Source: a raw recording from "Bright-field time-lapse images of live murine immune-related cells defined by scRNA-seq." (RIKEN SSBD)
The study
Single live mouse cells were filmed in bright field, then isolated by an automated cell picker and profiled by single-cell RNA sequencing, which gave each cell its type. One set covers three cell lines (T cell, leukemia, hematopoietic progenitor); another covers primary blood CD4+ T, CD8+ T and B cells.

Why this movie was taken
It is one of many single-cell recordings that pair label-free images with a sequencing-defined type. This cell was assigned to the leukemia line; the file name suggests it was imaged in a mixture of the three lines. Greyscale transmitted light, Nikon Ti2-E, 20x objective, one focal plane; brightness is optical contrast and depends on focus, not a reporter. 30 frames, 1 min apart, 0 to 29 min. The field is a 32 x 32 µm crop, 0.08 µm per pixel after 4x enlargement, with fixed contrast. The crop appears to be re-centred on the cell in each frame, so travel across the dish cannot be read, and neighbours or debris may shift because the crop moves. Any other cell in view is of unknown type. No treatment, stimulus or control is recorded; medium, temperature and substrate are unknown. The movie was not chosen for any event and may be uneventful.

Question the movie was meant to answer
What do the shape, outline and internal texture of a live cell of this type look like over about half an hour, and do they change?

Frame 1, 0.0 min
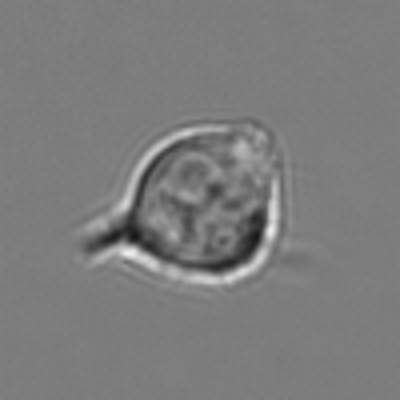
The subject is a single live mouse leukemia-line cell, about 12-13 µm across. Cells like this typically carry a large nucleus with prominent nucleoli in a thin shell of cytoplasm, enclosed by a membrane that a contractile actin-myosin cortex keeps under tension. Where the cortex is strong the surface is rounded; where actin polymerises or the cortex loosens, it can ruffle, bleb or extend. Half an hour is long enough for such a cell to remodel its surface several times, so the recording probes how stable its shape and internal texture are without any known stimulus.

At the start the cell is asymmetric rather than a resting sphere. Most of its edge is smooth and sharply bounded, which suggests an intact, tensed membrane, but one side draws out into a stalk a few micrometres long, and the roughly opposite side has a granular, irregular margin. That arrangement would fit a polarised cell with a uropod-like tail behind and a ruffling front, though the stalk could instead be a tether or an exploratory protrusion. A fainter out-of-focus streak beside the cell may be another process. Inside, dark patches and rounded bodies are probably nucleoli, chromatin and vesicles, but without labels the nuclear boundary remains uncertain.

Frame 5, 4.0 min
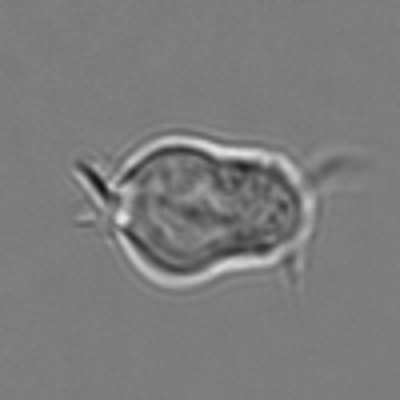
The cell moves off toward the side its stalk pointed to, then slows and stretches into a two-lobed body, so its cortex is being actively remodelled. Read against the faint fixed grain of the background, it shifts about 7 µm in the first minute, and a rounder body with only short projections at another edge now covers the place the stalk had reached. The stalk was therefore probably a leading protrusion the body moved into, though rolling or passive drift could add to the shift. Travel falls to about 2 µm/min by 3-4 min, while the cell becomes oval, tapers and lengthens to about 15 µm with a shallow waist, and thin processes appear at both ends.

The contents also segregate: the broad lobe is smoother and probably holds the nucleus, while the narrower lobe is packed with granules, probably organelles. Uneven actomyosin tension could squeeze cytoplasm into that lobe. In migrating T cells endo-lysosomes gather in the uropod (PMC13503823), so the granular lobe may be a rear, but the cell is nearly stationary while this layout forms. Division is less likely, given the unequal contents and no visible chromosome plate. The initial reading of the stalk as a tail is not supported.

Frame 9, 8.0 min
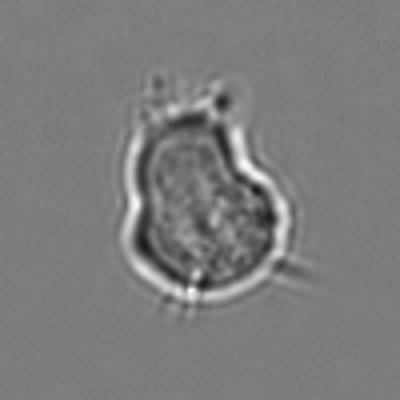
The cell now travels with its smoother lobe ahead and its granule-rich end trailing, so a front and a rear can be told apart although the outline keeps changing. It moves about 7 µm by 5 min and 11 µm more by 6 min, then slows to 4-5 µm/min as it turns. At 5 min the trailing, granule-rich end carries a ruffle and a faint veil, probably actin-driven membrane or membrane dragged behind. By 6 min those processes are mostly gone, the body is about 17-18 µm long, and this end bulges smoothly beyond a sharp waist. A contraction near the rear could pinch the cell there and help drive the body on. By 7 min the cell has shortened and lost the waist, and at 8 min it is bent, with a ruffled margin at the smoother end, which is now the leading side.

The granules stay mostly on the trailing side, opposite a smoother region with a faint inner contour, probably the nucleus, which seems to deform with the body. Granules behind and nucleus ahead strengthen the uropod suggestion; endocytic vesicles gather in the uropod of a leukaemic B-cell line in the same way (PMC9763939). The waist's reversal further disfavours division. Rolling may contribute to the apparent turn between 6 and 8 min.

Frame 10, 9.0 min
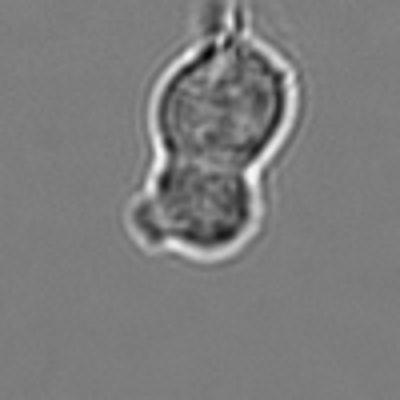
The cell contracts again around its middle and stretches from about 15 to 17 µm while advancing about 6 µm with its broad lobe in front, so waist formation recurs in a moving cell. A ring-like zone of cortical actomyosin probably narrows it to about 7 µm, separating the broad leading lobe from a smaller trailing one. A rounded, smooth-edged bulge about 3 µm across now protrudes from the trailing lobe. It looks like a bleb, which forms where pressure lifts membrane off a weakened cortex, though a blunt actin-driven protrusion is possible; either way it lies at the rear and is not carrying the cell forward.

The ruffled margin seen at 8 min is no longer recognisable, and from the same leading end a stalk extends beyond the crop, in the direction of travel. It is probably a leading process rather than a tail. Both lobes are now textured, so the smooth-versus-granular layout is less stable than I suggested, and the nucleus cannot be placed confidently. The earlier waist reversed, so this one alone does not indicate division.

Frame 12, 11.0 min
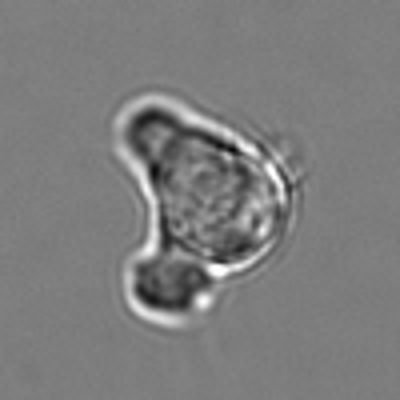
The cell tightens its neck and keeps travelling stalk-end first, about 8 µm by 10 min and 5 µm more by 11 min, so one front has won even though both ends are rounded. By 10 min the small bleb has gone, either retracted or absorbed as the trailing lobe beneath it swelled into a smooth cap. The neck narrows from about 7 to 5 µm and stays narrow at 11 min. Sustained cortical actomyosin tension there would hold a necked rear lobe behind the body and could help push contents forward out of it.

The broad lobe's flank draws into a sharp spike at 10 min that leaves only faint wisps by 11 min, so that process is short-lived. The leading end, a thick extension cut off by the crop at 10 min, is a blunt lobe at 11 min; the stalk has probably shortened and thickened as the body moved up into it.

The central body now shows a thin, curved contour beside the neck, plausibly the nuclear edge, with the lobes mainly cytoplasm. A nucleus ahead of a pinched rear lobe would suit amoeboid polarity with a uropod-like rear. The three-part shape argues further against division.

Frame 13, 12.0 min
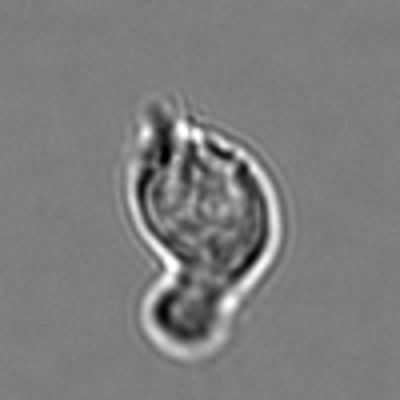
The cell straightens into one long axis and advances about 9 µm with a thin, irregular process in front and the rounded, smooth lobe trailing. The bend seen at 11 min is gone and the cell spans about 20 µm. The blunt leading lobe has narrowed to a stalk 2-3 µm wide beside a puckered margin, which suggests a leading process reorganising; local contraction may have emptied it, or it folded out of focus.

The rear lobe, broad and flattened a minute ago, is now nearly spherical and lies where part of the body was at 11 min, so it is being carried forward behind the body. The neck stays about 5 µm wide and the body tapers into it like a funnel, as expected if cortical tension is highest toward the rear. The inner contour now follows both flanks and no longer closes clearly across the neck; the nucleus may be deforming, though a focus change could do the same.

The steady direction of travel since 9 min makes this a front-to-rear polarity, with the rounded lobe as a uropod-like rear rather than a pressure-driven front.

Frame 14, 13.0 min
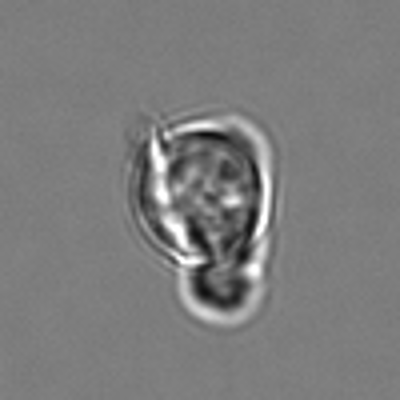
The cell shortens from about 20 to 16-17 µm and reorganises one flank while still advancing about 8 µm in nearly the same direction. The leading stalk has gone and the puckered margin beside it has become a smooth arc, with only a faint wisp left at that corner. The front now lies beyond the place the stalk had reached, so the body has probably flowed into it or over it rather than simply pulling it back. The trailing lobe is shorter and flatter, so some of its cytoplasm has probably flowed forward through the neck, which stays tight, as expected for a contracting rear.

A strong seam now runs from the former stalk base to the neck, setting a crescent 2-3 µm wide apart from the granular body. A broad bleb with old cortex beneath it could look like this. But overall width is still about 11 µm, so a contractile fold or overlapping flap within the existing flank seems likelier. Losing the stalk did not end the polarity, because the same lobe still trails.

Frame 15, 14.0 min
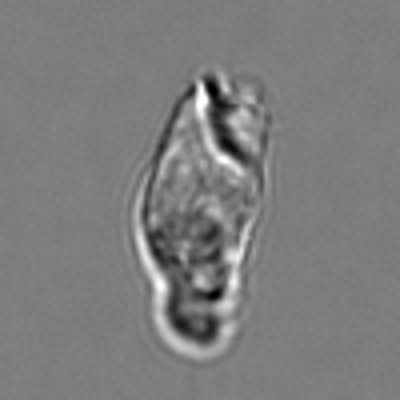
The cell stops advancing, shifting less than 3 µm, and lengthens at both ends from about 16-17 to 22-23 µm, its longest so far, while the waist loosens, so the tight neck was another reversible contraction. The body now runs into the rounded rear lobe with only a shallow indentation, and granular contents, including a rounded body about 2 µm across with a dark rim, sit where the neck was pinched. Relaxing cortical tension there has probably let cytoplasm and organelles, perhaps part of the nucleus, slide rearward into the opening.

The leading end, a smooth arc at 13 min, has drawn out to a point beside a thin, uneven flap about 4 µm wide, set off by a strong seam. This looks like a ruffle or folded lamella, probably actin-driven. The earlier seam on the other flank is gone; the cell may have rolled and carried that fold round, or one fold flattened as another formed. The ruffled end is the side that had been leading, so the front is being rebuilt while the rear briefly slackens and slips back.

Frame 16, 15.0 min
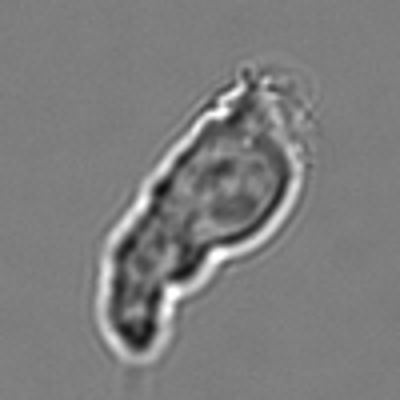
The cell surges forward about 13 µm, ruffled end first, and lengthens to about 24-25 µm as its short rear lobe becomes a granule-filled arm roughly 10 µm long and 5-6 µm wide. One flank is now indented in two steps while the other stays nearly straight, so cortical contraction is probably stronger on one side. The arm's tip has moved up about 9 µm while the front gained more, so the arm is being both drawn out and carried behind the body, with cytoplasm and organelles held in it.

The broad body now holds a rounded region about 7-8 µm across, with a thin inner contour along its flank and two large dark patches. These would suit a nucleus with nucleoli or dense chromatin, although a focus change may also have made them clearer. If so, most of the nucleus stays in the body ahead of the granules, which weakens my 14 min suggestion that part of it was entering the opening.

At the leading end, the flap and its seam have given way to a lacy margin with fine projections, probably a ruffle collapsing or retracting. The end-to-end difference persists and matches the direction of travel.

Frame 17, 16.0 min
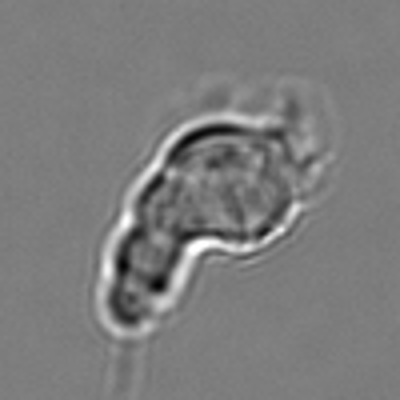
The cell advances about 9 µm with its broad body in front and shortens from about 25 to 21 µm, mostly by gathering that body, while its granule-filled arm trails. The tapered corner of the body has become a smooth arc, and the two-step indentation on the opposite flank is now a single deep bend. Stronger cortical contraction on that flank could explain the bend, though rolling may add to it. The arm is still 5-6 µm wide and now holds a rounded body about 3 µm across, probably an organelle cluster or vacuole.

Blurred veils reach about 3 µm beyond the leading end, so its ruffles have probably lifted out of focus; I was too quick at 15 min to read them as collapsing. A faint, straight streak off the arm's tip is clearer now. The tip itself has moved up about 10 µm in this minute, so the streak is probably a thin process trailing behind a moving rear, such as a retraction fibre, rather than an anchor holding the cell in place.

The nucleus-like region has lost its clear outline, so its position is uncertain again.

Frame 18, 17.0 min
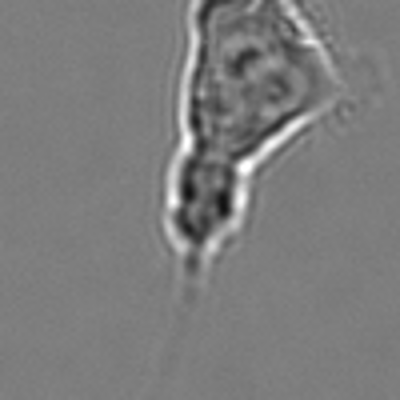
The cell spreads its broad body into a fan and draws the arm into a tapered tail, its clearest front-to-rear polarity so far. The visible front reaches at least 5 µm beyond its place at 16 min, while the tail tip shifts only about 5 µm, mostly sideways. The deep bend has opened into a nearly straight edge running from the neck to a thin, pointed corner. Actin-driven spreading, with the membrane stretched taut between the corner and the neck, would explain this, and the ruffles that were out of focus may have settled and flattened into that corner. The crop cuts off the leading end, so total length is unknown, but at least 20 µm is visible.

The arm is now about 7-8 µm long, still packed with dark granules, and its tip runs directly into the thin process beyond it, which points back roughly along the path the rear has taken. This resembles a uropod with a retraction fibre.

Two dark, curved patches are distinct again inside a rounded region of the body, with a faint contour toward the corner. They are probably nucleoli or dense chromatin, again favouring a nucleus in the body rather than the arm.

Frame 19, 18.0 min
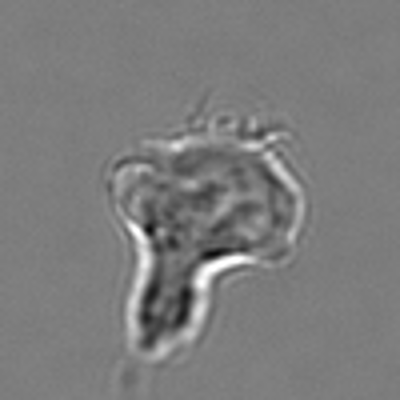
The cell stalls and draws its front back at least 3-4 µm, gathering its body while keeping the granule-filled tail in place. Its centre has moved only about 1 µm since 16 min, so this is remodelling without net travel. It shortens from at least 20 to about 18 µm, and the pointed corner has given way to a blunt, rounded side. The body is now about 15-16 µm across, so the taut membrane has probably slackened as cortical contraction pulled the body in.

A thin, rounded lobe about 3 µm wide now bulges from the previously straight flank, and fine projections fringe the end opposite the tail. Actin-driven ruffling would suit both, though the smooth lobe could be a bleb.

The tail is still about 8 µm long and 5-6 µm wide, with dark granules along both sides. Its tip is blunter, and the process beyond it now appears as a blurred streak, so the fibre probably persists out of focus. The tail tip has stayed within a few micrometres since 16 min, so it may be attached to the dish during this pause. The two nucleolus-like patches have become less distinct, streaky texture, leaving the nuclear outline uncertain.

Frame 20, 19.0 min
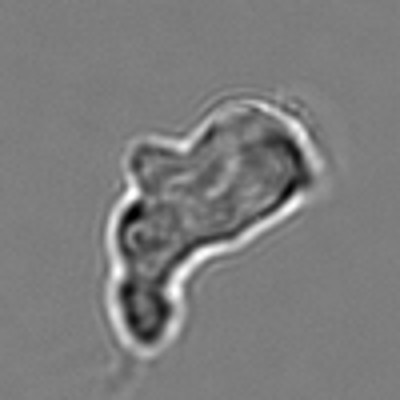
The cell sets off again, moving about 9 µm behind a smooth leading lobe as it narrows its broad body and lengthens from about 18 to 22 µm. The lobe is now only about 8-9 µm wide, and the fringe of projections has given way to a rounded cap with faint fuzz outside it. Cortical contraction along the flanks, driving cytoplasm into a less tense front, would explain this, though the ruffles may have folded back or left focus.

The thin rounded lobe beside the body has become a blunt, angular protrusion between two notches, so it is either retracting or buckling as the flank contracts.

The tail is now divided by a constriction about 4-5 µm wide. Its dark granules remain in the tip, while the swollen base holds a ring-like body about 2 µm across, probably a vesicle or vacuole. The tail tip has been pulled about 9 µm along with the body, so any attachment during the pause has let go, and the blurred process leaving the tip is now a trailing fibre. Curved internal contours could be nuclear folds, but no nuclear boundary closes.

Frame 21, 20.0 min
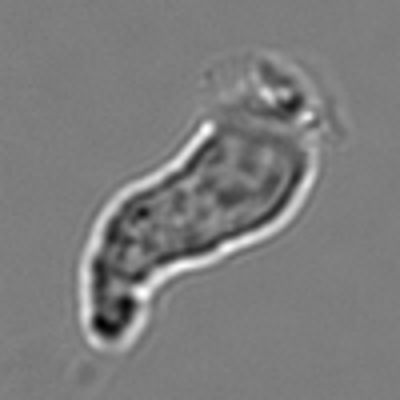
The cell throws out a broad, thin front and advances about 12 µm behind it, smoothing itself into a tapered body, its strongest front-to-rear layout so far. A fan-shaped veil about 12 µm wide now reaches 5-6 µm beyond the body, opposite the tail, bringing total length to about 27 µm. The sharp cell border breaks off where the veil begins, as expected where thick body gives way to a flat sheet. Actin polymerisation probably drives it, and the dense folds within it look like ruffles. The faint fuzz outside the cap at 19 min was probably this sheet out of focus, so I leaned too far towards pressure-driven bulging.

The angular side protrusion has been absorbed, and the tail's swollen base has merged with the body. Only a knob about 5 µm long remains behind a neck about 4 µm wide, still packed with dark granules and still trailing the blurred process. The knob itself moves up about 9 µm, so the rear is retracting in step with the front. The ring-like body is no longer recognisable. A curved contour and dark patches near the front could mark the nucleus, ahead of the granules.

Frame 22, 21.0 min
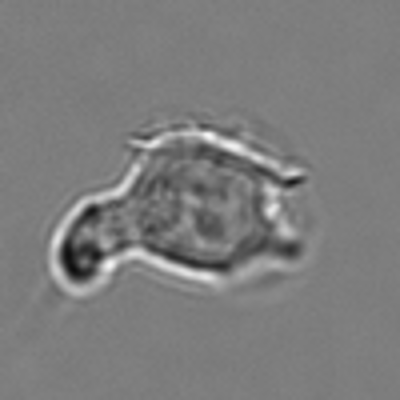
The cell withdraws its broad front, ends its advance and swings about its tail, so the extended layout of 20 min lasted about a minute. The leading edge falls back more than 15 µm while the granule-filled knob shifts only about 5 µm, and the cell's centre recoils about 10 µm. It shortens from about 27 to 21 µm while the body widens to about 11 µm, as expected if cortical contraction pulls the ends together and cytoplasm fills the middle. The fan-shaped veil has given way to a sharp ridge along one flank, with a spike at each end, and two short projections flanking a notch at the far end. The sheet has probably folded up and is partly seen edge-on; a faint thin skirt outside the opposite corner suggests some remains or that a new sheet is starting there.

The tail is still a rounded, dark-granule-filled knob, and its faint process keeps roughly the same direction while the body swings relative to it. A rear that holds while the front collapses and turns would fit, though rolling could contribute.

Two dark patches now lie within a rounded region bordered by a thin contour ahead of the tail, favouring a nucleus in front of the granules.

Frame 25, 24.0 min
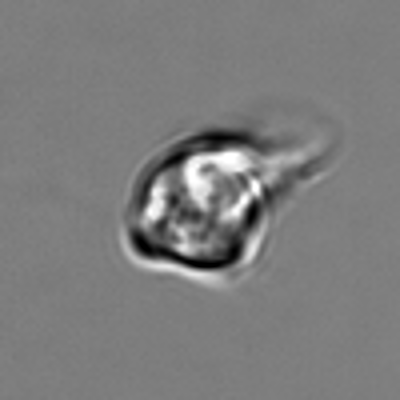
The cell turns by about a right angle from its earlier course and travels about 13 µm by 22 min and 15 µm more by 23 min, then stops, moving about 1 µm, as it pulls into a compact body at 24 min. At 22 min a thin veil, probably an actin-driven sheet, spreads at the corner facing the new direction, while the old tail has shrunk to a knob about 3 µm across and is carried along. By 23 min a smooth, blunt lobe about 7 µm wide leads and stretches the cell to about 21 µm; contraction probably pushes cytoplasm into it, while ruffles and spikes crowd the trailing end and the old tail is only a dark-edged corner. So the cell has built a new front rather than simply losing polarity, though rolling or drift of a loosely attached cell could add to so fast a shift.

By 24 min that lobe is no longer recognisable, and the body is about 11-12 µm across. A blurred process about 6 µm long leaves one side; it could be the lobe swung out of focus or a new protrusion. Stronger cortical tension, with partial detachment from the dish, would explain the compaction. The background keeps its contrast, so the stark internal contrast is more likely a thicker, lifted cell or membrane folds lying over it than a focus shift; the nucleus cannot be placed and chromatin condensation or damage cannot be inferred.

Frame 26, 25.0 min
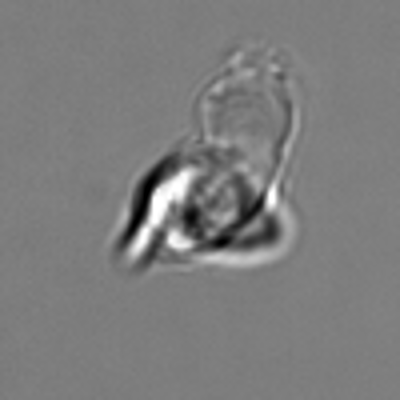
The cell reverses its compaction within a minute by spreading a thin, broad sheet from one side, about 8 µm long and wide, bringing its span to about 21 µm. The sheet is nearly clear inside with a fine, sharp edge, and its far margin is beaded and ruffled. Actin polymerisation probably drives it while granules and bulky organelles stay behind in the body; a large clear bleb is possible, but the uneven tip makes that less likely. The blurred process at 24 min reached nearly the same place on the dish, so it may have been this sheet lifted off the focal plane, and I probably overstated the cell's compaction.

Roughly opposite, the body tapers into a thick, blurred process about 2-3 µm wide, and a fold or flap lines a basal corner beside the sheet. This again resembles a front and rear, but the body shifts only a few micrometres and not toward the sheet, so the sheet is so far a probing protrusion that has not carried the cell. A rounded, mottled region about 6 µm across sits behind the sheet and could be the nucleus, though its boundary is incomplete.

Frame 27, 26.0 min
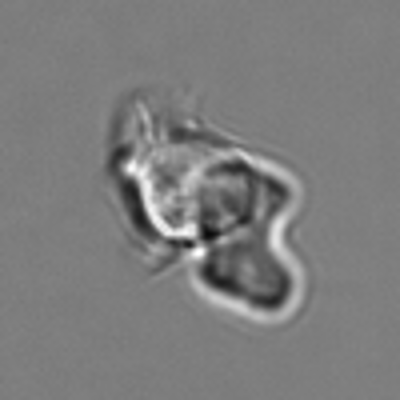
The cell withdraws its thin sheet and shifts its body about 5 µm, leaving a blunt lobe behind on the ground the body held a minute earlier. The lobe is about 8 µm wide and 6-7 µm long, smooth-edged and poor in granules. It emerges near the basal fold seen at 25 min and has a similar border, and its outer end stays close to where that fold lay, so it was probably drawn out as the body moved away rather than pushed outward, though contraction forcing cytoplasm into it or rolling could contribute. A deep notch separates it from a smaller shoulder, suggesting that cortical tension varies along this flank.

Only folds and short spikes remain on the former sheet's side, probably the sheet collapsing or lifting out of focus. The thick process has also gone, leaving a fine straight fibre near the lobe's base, possibly a retraction fibre. The front and rear suggested at 25 min did not hold.

The rounded region, about 5-6 µm across, now has a more continuous dark rim between the granular body and the lobes. That modestly supports a nucleus, although a large vacuole or overlapping folds remain possible.

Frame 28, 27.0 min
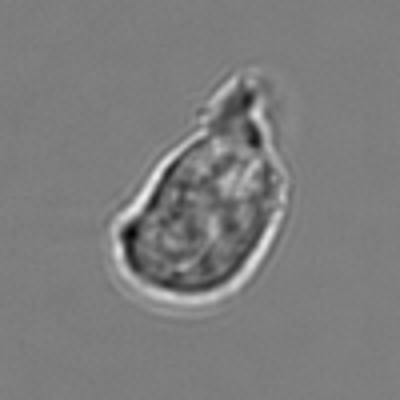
The cell smooths its folded, notched surface into a single pear-shaped body within a minute and almost without moving, so the blunt lobe at 26 min was short-lived. Both lobe and notch are gone, and the cell now spans about 19 µm by 10-11 µm, with a continuous border around most of its broad end. Its centre shifts only about 1 µm and the new body covers the ground of both the old body and its lobe. Its cytoplasm has probably flowed together as cortical tension evened out, although settling or rolling could also have opened the folds.

At the narrow end, the cell draws out a blunt process about 5 µm long and 4 µm wide, while a small dark-edged corner and a beaded patch of flank remain as local irregularities. This recalls the earlier tailed shape, but without travel in this minute one frame cannot show whether the narrow end is a rear or a new front.

Granules are now spread through the body, and the dark-rimmed region has vanished. That weakens my nuclear reading at 26 min, since overlapping folds could have made the rim. A thin curved contour in the broad end may be a nuclear edge, but does not close.

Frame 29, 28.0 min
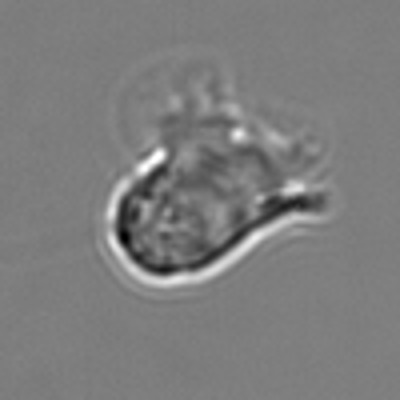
The cell moves about 8 µm with its narrow end in front and opens that end into a broad, ruffling side, so the blunt process at 27 min was a front, not a rear re-forming. Faint, blurred lobes now extend up to about 6 µm from this side, the largest about 9 µm across, with dense folds at its base. The sharp cell border stops abruptly on one flank where they begin, much as it did beside the veil at 20 min. Actin-driven sheets lifting off the focal plane fit best, though out-of-focus blebs are possible and the defocused halo exaggerates their extent.

Beside them, the cell draws out a dark, tapered spike about 3-4 µm long. The adjoining flank, convex before, is now straight to slightly concave, as expected if cortex and membrane are pulled taut towards the spike.

The trailing end stays smooth, rounded and granular, so a front-to-rear layout returns, again with granules behind. The curved contour I considered a nuclear edge is no longer recognisable; tilting or defocus could have hidden it.

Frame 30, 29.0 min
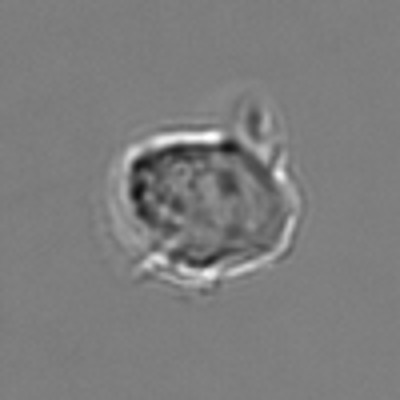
The cell turns again and moves about 9 µm toward the side its spike pointed to, then rounds up to about 14 by 12 µm, ending the movie near its starting size. The body now covers the place the spike had reached, so it probably moved into that process, while contraction of the cortex pulled in the blurred lobes; rolling or folding could hide some of them. The flank pulled taut towards the spike at 28 min is no longer recognisable.

Remodelling has not stopped. The cell still holds out one blurred process about 4-5 µm long, while a seam, small folds and a faint skirt edge other flanks, probably remnants of ruffles or new ones.

Granules and small ring-like vesicles crowd the trailing half, while the smoother leading half holds two dark patches and thin curved contours. These suggest a nucleus with nucleoli or dense chromatin, but no boundary closes.

Over half an hour the cell has migrated with repeated, reversible protrusion and contraction: it covered close to 200 µm of winding path, ended about 39 µm from its start, kept the same granular end trailing from about 4 to 20 min, and did not divide.

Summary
This leukemia-line cell behaves as a motile, soft body under a contractile cortex: actomyosin probably squeezes its rear and moves cytoplasm about while actin polymerisation pushes out thin sheets, although neither was labelled. The faint fixed grain of the background slides past the cell, so its travel can be read: about 6-7 µm/min on average, with pauses. It first moved toward its one stalk (0-2 min) and slowed while it formed a waist (3-4 min). From 4 to 20 min it migrated about 74 µm net with the same granule-rich end trailing. In that time the rear was pinched into a rounded lobe behind a neck about 5 µm wide (9-13 min), loosened and filled with granules (14 min), and became an arm and then a tail with a thin trailing process (15-20 min). The front changed from a stalk (9-12 min) to ruffles (14-16 min), a fan (17 min) and a broad veil (20 min), the longest layout at about 27 µm. The front then collapsed, and the cell recoiled and turned by about a right angle, moving about 28 µm in two minutes behind a new veil and lobe (21-23 min). It stalled while sheets and lobes came and went (24-27 min), then moved about 8 µm toward a ruffling side and 9 µm toward a spike before rounding up to about 14 by 12 µm (29 min). It neither divided nor visibly broke down.

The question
The movie answers partly. For shape and outline the answer is clear: this cell changes strongly, reversibly and mostly within a minute, from compact (0, 29 min) to necked (12 min), to fanned and tailed (17 min), and to a veiled form (20 min). Much of this is the shape cycle of a migrating cell. Its border alternates between smooth arcs, ruffles and thin sheets.

Texture is answered less well. Granules, ring-like bodies and dark patches recur, and granules mostly gather in the trailing part. No nuclear boundary closes convincingly, and a single focal plane mixes real rearrangement with tilt, folds and defocus, as in the stark contrast at 24 min. One cell cannot show what is typical of the line: two other cells assigned to it moved far less, with median steps of 1.3 µm/min.

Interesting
1. The cell kept one granule-packed end behind for about 16 min (4-20 min), first as a lobe and then as a tail, while its front was rebuilt several times. This fits a uropod, where endo-lysosomes gather in migrating T cells (PMC13503823). The rear moved with the cell, pausing only at about 16-18 min, so the thin process is more likely a trailing retraction fibre than a lasting anchor. I am confident of the trailing end, less of its molecular identity. Wide-field tracking, with labels for myosin and uropod proteins such as phosphorylated ERM, would test it.

2. The cell formed and released waists repeatedly (6 min, 9-13 min) between its body and its trailing lobe, and travelled fast both while pinched and after the neck opened. Local cortical contraction may act as a reversible valve between rear and body. The reversals are clear, but the mechanism is a guess. Myosin imaging with and without blebbistatin, in three dimensions to exclude rolling, would test it.

3. The cell moved toward the side where a stalk or spike had just appeared (0, 9-12, 28 min), and its body then covered the place the process had reached. These processes may explore or pull before the body follows. But the thin sheet at 25 min did not carry the cell, so not every protrusion leads. Faster imaging of membrane and F-actin, with Arp2/3 inhibition and adhesion markers, would separate leading, probing and pressure-driven protrusions.

